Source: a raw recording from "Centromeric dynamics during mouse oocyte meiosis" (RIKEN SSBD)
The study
Confocal time-lapses of mouse oocytes in meiosis, on SUMO, PIAS ligases, Sgo2 and PP2A at centromeres, and on centromeric cohesion.

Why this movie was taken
It is one of several recordings of oocytes expressing a two-colour kinetochore fusion. This oocyte has mEGFP-Rec8f-mCherry-CENP-C, whose Rec8 fragment is cleavable by its name; others have a version named non-cleavable (nc). In the fusion's order, the Rec8 fragment lies between mEGFP and mCherry-CENP-C. Left panel: fluorescence, maximum projection of 5 planes 3.9 µm apart; green mEGFP, magenta mCherry, probably both on the fusion (the archive's colour key seems copied from another set); overlap looks white. Right panel: transmitted light, middle plane only. 165 frames, about 2.03 min apart, 0 to 332.8 min; 0.138 µm per pixel, 35 µm field. The stage at the first frame is not recorded, and no treatment is stated. Ten frames are missing and black. Whole-field jumps are probably re-centring by the microscope. Images are smoothed, gamma 0.8, with fixed contrast per channel; bleaching is uncorrected, and a weak channel may show mostly background. With only five widely spaced planes, spots can be missed.
Question the movie was meant to answer (inferred from the construct): do the green and magenta signals at kinetochores stay together or change relative to each other during meiosis, and if so, when?

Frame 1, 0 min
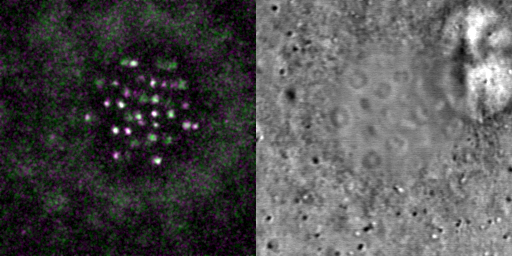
A mouse oocyte is in meiosis with its chromosomes condensed and its cleavage sensor docked at kinetochores. In meiosis I, 20 bivalents are held together by Rec8 cohesin and attach to a spindle built without centrosomes. Once the anaphase-promoting complex destroys securin and cyclin B, separase cleaves arm Rec8 so that homologs part, while Sgo2-PP2A keeps centromeric Rec8 dephosphorylated and resistant until meiosis II. In the fusion, CENP-C anchors mCherry to the kinetochore and the Rec8 fragment links it to mEGFP, so cutting there should release mEGFP and leave mCherry behind. The experiment asks whether, and when, that happens.

At present the sensor appears largely intact: about 30 kinetochore spots are visible, and many carry both fluorophores. Some look biased toward one, but weak signal and sparse planes make single-spot ratios unreliable. In transmitted light, ring-shaped chromosomes lie in a smooth, organelle-poor zone, probably the spindle region, which also shows as a dark area in the diffuse fluorescence. The rings suggest bivalents still joined by chiasmata, hence meiosis I before anaphase. Their scatter across roughly 15 µm, without a visible plate, fits either prometaphase or a metaphase plate viewed down the spindle axis; one frame cannot separate these.

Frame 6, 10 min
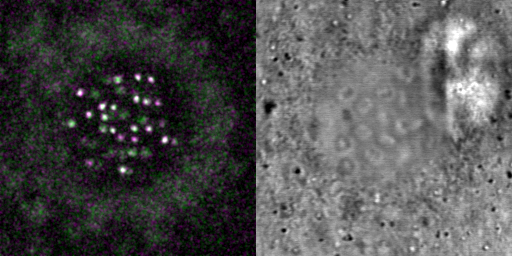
The spindle holds its chromosomes without separating them, and the sensor still looks intact: kinetochores carry both fluorophores throughout, with no progressive loss of mEGFP, so there is no evidence yet of separase cutting at kinetochores.

Many kinetochores now resolve as neighbours about 1.5 µm apart, and most of these pairs lie along roughly the same direction. Such shared orientation suggests bioriented chromosomes, favouring a metaphase-like plate seen nearly down the spindle axis, where partners at different depths project side by side. Individual spots brighten and fade between frames, probably as kinetochores cross the widely spaced planes, so small colour shifts are not cleavage.

The pairs alone could be homologous kinetochores viewed obliquely or sister kinetochores in meiosis II, but the ring-shaped chromosomes still favour bivalents and so meiosis I. The persistent refractile body beside the organelle-poor zone is more likely a droplet left in the cytoplasm by microinjection than a polar body, since sibling oocytes carry a similar body, round in some, inside the cell; its identity here is still a guess.

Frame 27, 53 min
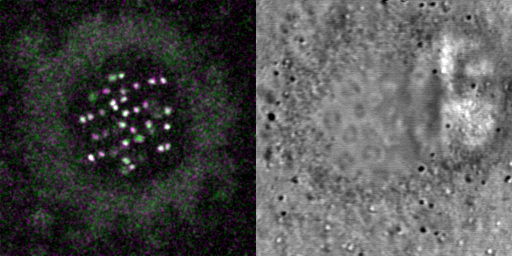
The spindle keeps its chromosomes under balanced attachment, and the oocyte has not begun anaphase. Kinetochores stay in a round array about 12-13 µm across, many still in closely spaced pairs, without dividing into two departing sets. The pairs keep a common direction, which turns together by perhaps 20-30° between 10 and about 32 min and then roughly holds. This coordinated turn supports biorientation on one spindle that rotates or tilts as a unit. Seen nearly end-on, even a small tilt of its axis would shift how partners project.

Both fluorophores persist on most kinetochores, and spots biased toward one change from frame to frame, so sustained mEGFP loss is not evident. Separase is probably still inhibited by securin and cyclin B1-CDK1. That fits metaphase I before the anaphase-promoting complex is fully active, or metaphase II arrest, in which Emi2 restrains that complex. Neither the unchanged refractile body nor about 30-35 visible spots settles the stage, since 20 bivalents and 20 sister pairs could each give about 40.

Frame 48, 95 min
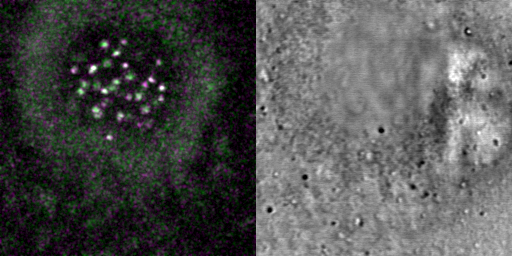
The spindle shifts and turns while keeping its chromosomes in metaphase-like balance, with no anaphase. Its kinetochores stay in one round array about 12-13 µm across, and between 61 and 89 min the array slides gradually by about 6 µm relative to the refractile body. Paired kinetochores turn steeper together until about 67 min, but by 81-95 min their shared direction is much less evident. Probably the spindle is tilting closer to end-on, so partners project over each other, though some chromosome rearrangement is possible. The sideways shift could be actin-driven spindle positioning, as in other mouse oocytes, or the whole oocyte rolling; without a clear cortex these cannot be separated.

The chromosome rings become harder to see, most simply because they leave the single transmitted plane. The fusion keeps mEGFP on most kinetochores alongside mCherry, so cleavage is still not evident and separase is probably still inhibited. The meiotic stage remains unresolved.

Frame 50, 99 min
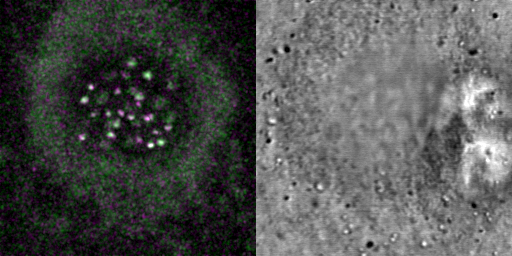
The spindle keeps holding its chromosomes in balance, with no anaphase. Its kinetochores stay in one round array about 12 µm across, and no gap opens through it. The pattern of bright kinetochores changes abruptly between 95 and 97 min, then many are recognisable at 99 min, including a close pair at the array's edge. Because cytoplasmic granules and the refractile body also look different, a refocus or roll that brings other depths into the five planes explains this better than rapid chromosome reshuffling. The drop to somewhat fewer visible spots is then not kinetochore loss.

Chromosome texture, with a few faint ring-like outlines, becomes clearer again inside the organelle-poor zone by 97-99 min. This supports the earlier reading that the rings had merely left the transmitted plane.

The fusion still shows mEGFP beside mCherry on many kinetochores, and colour-biased spots show no common trend. Separase is therefore probably still inhibited, and the meiotic stage remains open.

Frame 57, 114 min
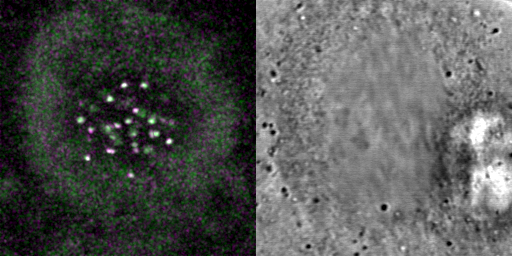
The spindle still holds its chromosomes without anaphase. Kinetochores form one array about 12 µm across, and no two sets move apart. By 106 min several close neighbours share a direction again, roughly across the array, and a few such pairs persist at 112-114 min. That direction lies across or oblique to the axis along which the organelle-poor zone is lengthening, so many of these neighbours may belong to different bivalents lying side by side; they are not good evidence for biorientation. The sparse planes leave only about 25 spots visible at the end.

The organelle-poor zone looks longer and more sharply bounded by 112-114 min, with streaky texture inside, while the array lies off-centre within it. Probably a tilting or rolling spindle shows more of its length at this depth. The streaks could be microtubule bundles or chromosome arms. The array's small shift relative to the refractile body, whose profile also changes, fits a roll as well as active spindle movement.

The fusion keeps both fluorophores on most bright kinetochores, without progressive mEGFP loss, so cleavage remains undetected and the meiotic stage unresolved.

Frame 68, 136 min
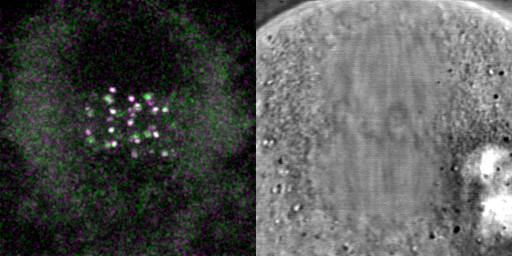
The spindle now lies nearly side-on, still in metaphase and most likely in meiosis I. Its organelle-free barrel, about 25 µm long, shows microtubule-like streaks along its length from about 118-122 min. The kinetochore array flattens from about 12 to 9 µm along that axis but stays 12 µm wide, so the earlier round array was an oblique view. By 136 min its kinetochores form two loose rows with others between, as stretched bivalents would, and a chromosome ring at mid-spindle suggests that chiasmata still hold.

The oocyte's cortex comes into view beyond one pole, while the array moves roughly 4 µm toward it relative to the refractile body. This fits spindle migration along its long axis, actin-driven in other mouse oocytes, although the oocyte may also be rolling. The cortical arc places the refractile body inside the oocyte's outline, so it is not a polar body and may be an injection droplet.

The fusion keeps mEGFP beside mCherry on most kinetochores, so separase cleavage remains undetected.

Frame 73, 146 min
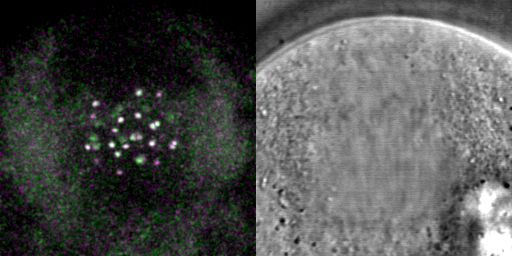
The oocyte is still in metaphase, and the bivalents are pulled taut across the spindle, which strengthens the case for meiosis I. At 140 min the kinetochores form two facing rows about 4-5 µm apart, wide for metaphase II sister pairs but expected of homologous kinetochores. At 142-144 min, short streaks between the rows run along the spindle axis, probably stretched bivalents.

The separation is not anaphase onset. The rows stop parting, and by 146 min kinetochores fill the gap and the array is rounder, about 11 µm along the axis. Because spindle streaks fade too, the spindle is more likely tilting than losing alignment.

Both array and cortex shift away from the refractile body, and the array nears the cortex by only about 1 µm. This weakens the earlier migration reading in favour of rolling, refocusing or cytoplasmic flow.

Most bright kinetochores keep mEGFP with mCherry, so chiasmata and sensor alike suggest separase is still inhibited.

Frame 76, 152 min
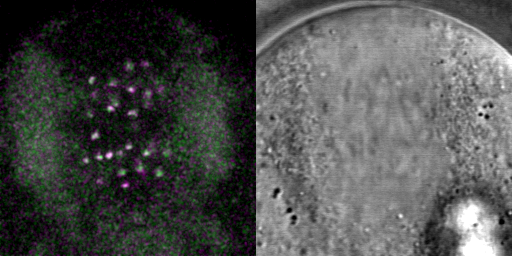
The oocyte enters anaphase, most likely anaphase I, with homologous chromosomes beginning to part. The kinetochore array is about 10 µm long at 148 min and 12 µm at 150 min, still without a clear gap, but by 152 min it spans roughly 17 µm along the spindle axis. Two loose groups now lie about 9 µm apart, with an almost empty zone between them and one or two kinetochores trailing at its edge. Tilting alone would not readily open such a gap while the array keeps its width.

The anaphase-promoting complex has probably destroyed enough securin and cyclin B1 to free separase, which cuts arm Rec8 and releases chiasmata so that spindle pulling moves homologs poleward.

Many kinetochores now look dimmer and biased toward mCherry, the first hint of sensor cleavage, yet several retain mEGFP. Cutting may be incomplete or slowed by Sgo2-PP2A, and a single frame with sparse planes cannot confirm sustained mEGFP loss.

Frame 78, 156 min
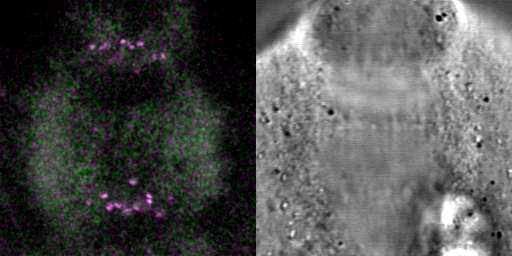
The oocyte drives through anaphase, very probably anaphase I, and begins extruding a polar body. Kinetochores gather into two rows whose centres part from about 9 µm at 152 min to 17 at 154 and 22 at 156 min, slowing in the second step; one or two lag behind. The stretch exceeds what poleward movement alone would readily give, so the spindle is probably elongating too. A faint transverse band midway between the rows may be its microtubule overlap zone. The cortex over the near pole bulges by 156 min into a lobe about 20 µm wide with pinched flanks, and one row reaches its base. In other mouse oocytes, F-actin switched on by CDK1 inactivation pushes the anaphase spindle into the cortex and makes it protrude (PMC6168559); actomyosin probably pinches the flanks.

The sensor now begins to answer the question. Mean mEGFP at kinetochores falls to about 70% of its metaphase level at 152 min, 50% at 154 and 40% at 156, while mCherry stays near 80%, so most kinetochores become mCherry-dominated and diffuse mEGFP remains in the cytoplasm. So coordinated a loss over three frames fits separase cutting better than bleaching or focus. Sgo2-PP2A apparently does not fully shield this CENP-C-tethered Rec8 fragment, perhaps because it sits outside the protected inner centromere.

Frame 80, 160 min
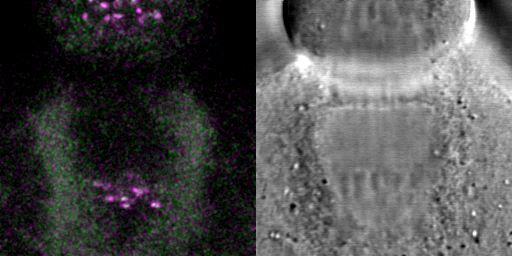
The oocyte moves into late anaphase and early cytokinesis, pushing one chromosome set into the forming polar body. Kinetochore rows part from about 21-22 to 24 µm by 158 min, then at least 25 µm at 160, when the outer row meets the edge of the field; separation is slower than the earlier steps. The outer row moves from the lobe's base to about 6 µm beyond its neck, while the lobe rounds up and its flanks cut in, probably as an actomyosin ring tightens. The neck remains broad, so abscission is far off.

The spindle's midzone sharpens into a thin, beaded transverse line midway between the rows, supporting the earlier overlap-zone reading; in other cells, such antiparallel overlaps help push poles apart and guide the furrow. The neck still lies several micrometres outward of it. Parallel streaks at both kinetochore rows are probably chromosome arms. The laggard is no longer distinct, so it has either caught up or left the planes.

Kinetochores in both sets remain mCherry-dominated, keeping roughly 40% of their metaphase mEGFP on average, so sensor loss persists but is still partial.

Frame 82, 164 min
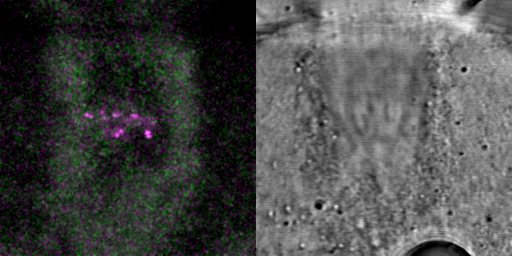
The oocyte's furrow moves onto the spindle midzone, marking out a large first polar body. The neck lay about 6 µm outward of the midzone line at 160 min but is only 1-2 µm from it at 162, and the lobe widens from about 26 to 31 µm. Cytoplasm probably flows into the lobe as the actomyosin ring settles near the midzone. The neck stays about 18-19 µm wide, so constriction itself is still limited.

The chromosome set kept in the oocyte holds its distance from the midzone, so separation has probably nearly stopped. The other set has left the field.

By 164 min several retained kinetochores appear as doublets about 0.7 µm apart, and some chromosomes look V-shaped with their arms trailing toward the midzone. Both fit sister chromatids still joined at the centromere, supporting anaphase I. If so, endogenous centromeric Rec8 survives although the sensor is cut. Sensor loss deepens at 162-164 min: mEGFP at the retained kinetochores falls by a further third or more, to about a fifth of its metaphase level, while their mCherry barely changes, leaving the spots almost purely mCherry. The sensor therefore reports separase activity, not loss of protected cohesion.

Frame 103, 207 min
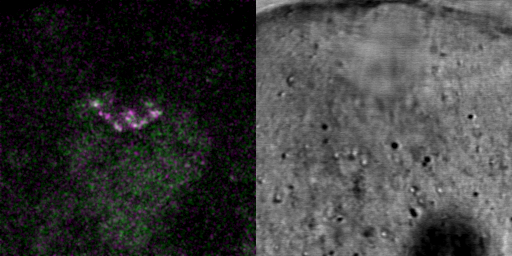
The oocyte completes most of polar-body cytokinesis and appears to shut separase off again, allowing intact sensor to rebuild on its kinetochores. The furrow closes first: its neck, about 18 µm at 164 min, narrows to roughly 6 µm by 170, and by 187 min the two edges nearly meet in one cortical line. Abscission itself cannot be resolved. A smooth, organelle-poor wedge remains between cortex and kinetochores, probably spindle remnant.

Kinetochores stay almost purely mCherry, with about a fifth of their metaphase mEGFP, through about 187 min; a few carry more mEGFP at 189-193, and many carry both by 203-207, when mean mEGFP reaches about 40% of its metaphase level while mCherry is nearly steady. So the recovery is real but partial. Freed mEGFP has no CENP-C anchor, so newly made fusion is probably loading and staying uncut. In other mouse oocytes separase is active only briefly at anaphase I and is then re-inhibited, mainly by cyclin B1-CDK1, on the way to meiosis II (PMC12436617).

The retained kinetochores stay in one array about 10 µm wide, now cupped toward the cortex; no nucleus appears, but a metaphase II plate is not yet evident.

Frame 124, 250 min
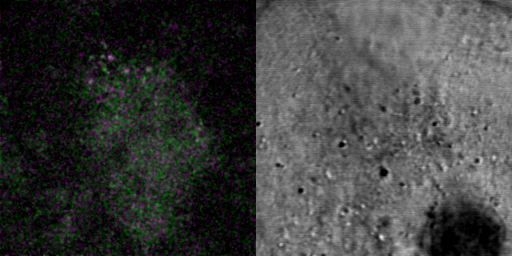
The oocyte's retained chromosomes spread out of their compact post-anaphase array, probably as a meiosis II spindle starts to reorganise them. The kinetochores hold a cupped band about 10 µm wide and 4-5 µm deep through 221 min. They then disperse into separate spots by 227-235 and form a loose ring about 11 by 9 µm at 244. No nucleus forms, so chromosomes probably stay condensed under sustained CDK1 activity. Spreading fits prometaphase II, but the same array turned face-on would also look ring-like. The smooth region's shifting, blurred boundary makes some rolling likely, and no metaphase II plate is evident.

Several kinetochores keep mEGFP with mCherry through 244 min, so the sensor regained after anaphase persists and separase is probably still inhibited. By 250 min only a few faint kinetochores remain visible. Both fluorophores weaken, while array and cortex shift several micrometres away from the refractile body and granules sharpen. Depth change, with bleaching, explains this better than renewed cleavage.

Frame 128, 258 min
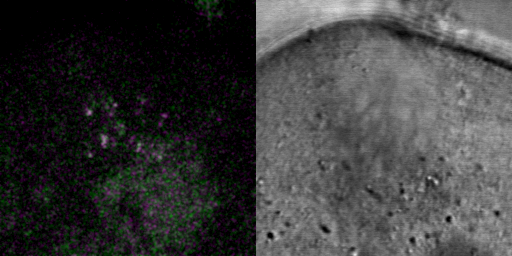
The oocyte keeps its chromosomes spread in what is probably a re-forming meiosis II spindle, with no plate yet. Kinetochores are clear again by 252 min and form a loose array about 8-10 µm across, which changes its pattern without tightening into a band. They occupy the inner part of the smooth, organelle-poor zone, where faint curved streaks at 256-258 min could be chromosome arms or spindle microtubules. This fits prometaphase II, although an oblique view of an aligned plate is not excluded.

Many visible kinetochores carry mEGFP with mCherry, so their fading at 250 min was mainly a depth effect, as suspected. The regained sensor still shows no renewed loss, and separase is probably still inhibited.

Cortex, kinetochores and refractile body all shift the same way, mostly oocyte drift or re-centring. Beyond the cortex, granular material with mEGFP enters view by 256 min, perhaps the first polar body holding inherited fusion or freed mEGFP, but its identity is uncertain.

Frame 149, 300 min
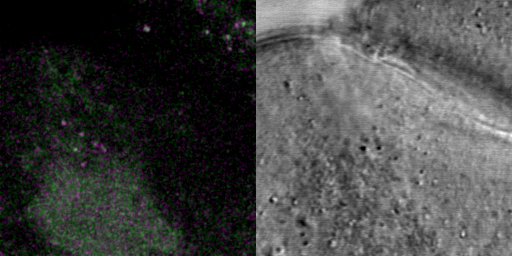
The oocyte still holds its retained chromosomes in a loose array without anaphase II, most likely in prolonged prometaphase II, and its first polar body comes into view. Kinetochores form a ragged band about 10 µm wide at 272 min and a looser, rounder group about 8 µm across at 286. They lie in the inner part of the smooth zone, with no stable plate, although changing tilt could disguise one.

Between 290 and 292 min visible kinetochores drop from about 15 to a handful, then about 18 are seen again at 296 and about 10 at 300. Such quick loss and return shows chromosomes moving in and out of the sampled planes as the oocyte rolls or is refocused, not chromosome loss. From about 292-294 min the granular body beyond the cortex contains several kinetochore-like spots, strengthening its identification as the first polar body.

Many of those spots carry mEGFP with mCherry, so the polar body's chromosomes may also have regained intact sensor. The oocyte's few remaining spots lean toward mCherry in places, but dimness, bleaching and sparse planes prevent calling renewed cleavage.

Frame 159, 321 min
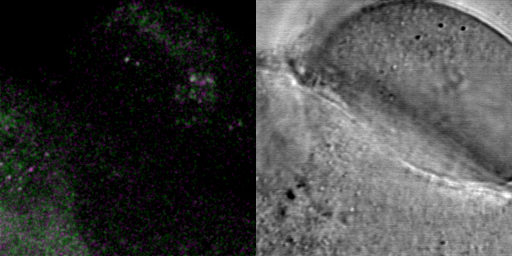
The oocyte and its first polar body both keep condensed chromosomes without rebuilding a nucleus, and neither shows a second division. As drift or re-centring carries the polar body into view, its rounded outline spans at least 30 µm, matching the large lobe cut off earlier, and its membrane runs separately from the oocyte's cortex.

By 321 min its kinetochores form a cluster about 5-6 µm across, over curled, chromosome-like texture in a granule-poor area. This confirms the polar-body identification. About 10 µm away, one or two outlying spots recur from 300 min and end as a pair 1.5 µm apart, probably sister kinetochores on a chromosome not gathered with the rest.

The oocyte's kinetochores form a loose band about 10 µm wide at 310 min, then mostly vanish by 315-317, probably through depth change; a few return at the field's edge by 321. At 300-313 min they hold a smaller mEGFP share than the polar-body kinetochores in the same frames (about 0.4 against 0.5), so uniform bleaching cannot explain the difference. Renewed cleavage, poorer reloading or differences in depth remain possible; no chromatids separate.

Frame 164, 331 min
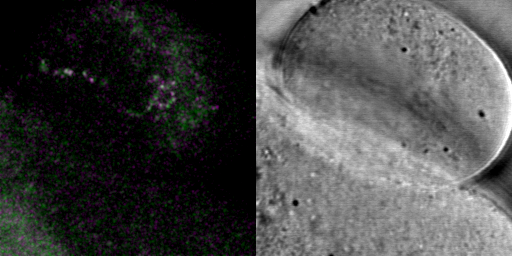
The first polar body keeps its chromosomes condensed but poorly gathered, with no sign of a second division. By 331 min its rounded outline, about 32 µm across, is nearly complete and meets the oocyte at sharp clefts. Inside, a kinetochore cluster about 4-5 µm wide lies beside several outlying kinetochores strung over about 8 µm toward one side. This corrects the earlier idea of one stray chromosome: several are probably scattered, perhaps because the polar body lacks a well-organised spindle. Group-to-group distance does not grow steadily (about 13 µm at both 327 and 331 min), which argues against anaphase. The number visible changes as the planes and framing shift.

Many of these kinetochores carry mEGFP with mCherry, consistent with intact sensor and little separase activity there. The oocyte's own kinetochores have left view, so their mCherry bias remains unexplained. The clearest coordinated mEGFP loss is therefore still that at anaphase I, followed by recovery.

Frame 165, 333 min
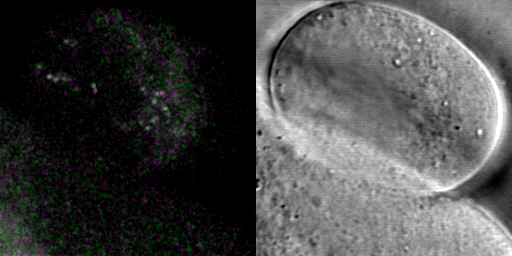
The first polar body keeps two chromosome groups, with no second division by the end of the recording. Its main kinetochore cluster looks looser, about 5-6 µm long, while several outlying kinetochores persist, joined by a pair not seen at 331 min. The groups remain about 13 µm apart, again arguing against anaphase. The body's outline and most outliers shift together by 2-3 µm, and granules sharpen or invert contrast, so drift and refocusing explain most of the changed pattern. Dark clumps now visible near the main cluster could be chromosomes or organelles.

Several polar-body kinetochores still carry mEGFP with mCherry, consistent with uncut sensor. The oocyte's own chromosomes remain out of view, so whether it reached metaphase II is unknown. The fusion's main answer stands: mEGFP falls from kinetochores over about 10-12 min, from 152 to 162-164 min, as anaphase I is under way, then partly returns, most simply through separase cleavage followed by renewed loading of intact sensor.

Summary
Cohesin holds chromosomes together against spindle tension until separase cuts its Rec8 subunit. For about 150 min the oocyte held its chromosomes in balance, while the spindle tilted and the sensor kept mEGFP and mCherry at most kinetochores. A side view at 136-144 min showed two facing kinetochore rows with apparently stretched bivalents between them, most consistent with metaphase I. Anaphase began by 152 min. The rows were about 22 µm apart by 156 min, as mEGFP fell from kinetochores and the cortex bulged. The furrow then settled near the spindle midzone (162 min) and had nearly closed by 187 min, cutting off a large first polar body. mEGFP partly returned to kinetochores from about 189 to 207 min, probably as separase was shut off and new fusion loaded. The oocyte's chromosomes spread after 227 min without forming a nucleus or a convincing metaphase II plate, then left view. The polar body kept scattered, condensed chromosomes to 333 min.

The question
The movie answers this clearly for timing, and its sibling recordings support the mechanism. The two signals stay together on most kinetochores from 0 to 150 min. Mean mEGFP then falls to about 70% of its metaphase level at 152 min, 50% at 154, 40% at 156-160 and about 20% at 162-164, while mCherry falls much less; this low persists to about 187 min. mEGFP climbs back to about 40% by 203-207 min. Later its share of the signal rises a little further, only because mCherry fades faster. In the one non-cleavable recording followed through anaphase, kinetochores kept an unchanged mEGFP share (about 0.5) throughout, while two other cleavable oocytes lost and regained mEGFP in the same order. That makes separase cleavage of the Rec8 fragment the best explanation, rather than bleaching, focus or anaphase movement. No second anaphase was seen, so meiosis II cleavage remains untested.

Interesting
1. Retained kinetochores appeared as close doublets on V-shaped chromosomes at 164 min, although the sensor was cut. Tethering at CENP-C may place this Rec8 fragment outside Sgo2-PP2A protection. I am moderately confident. Tethering PP2A beside the sensor, or moving the sensor to the inner centromere, would test this.

2. mEGFP returned after anaphase in the oocyte and was also present on polar-body kinetochores, while at 300-313 min the oocyte's kinetochores held a smaller mEGFP share than the polar body's in the same frames (about 0.4 against 0.5). New loading is likely; the difference between compartments is measurable here but its cause is uncertain. Photobleaching, blocking translation after anaphase, and deeper, denser z-stacks of cleavable and non-cleavable sensors would test both.

3. The polar body was unusually large, over 30 µm long, and held two kinetochore groups about 13 µm apart. Its size is clear, and a midzone lying deep in the oocyte could explain it: in other mouse oocytes, weak spindle movement after anaphase onset or a long anaphase spindle predisposes to large polar bodies (PMC6168559). The non-cleavable oocyte also made a big polar body, so sensor cleavage is not needed for it. The groups could be chromosomes scattered without a good spindle, or an earlier, unseen segregation; I favour scatter only weakly. Whole-oocyte imaging with tubulin and chromosome markers, plus actin perturbation, would separate these.

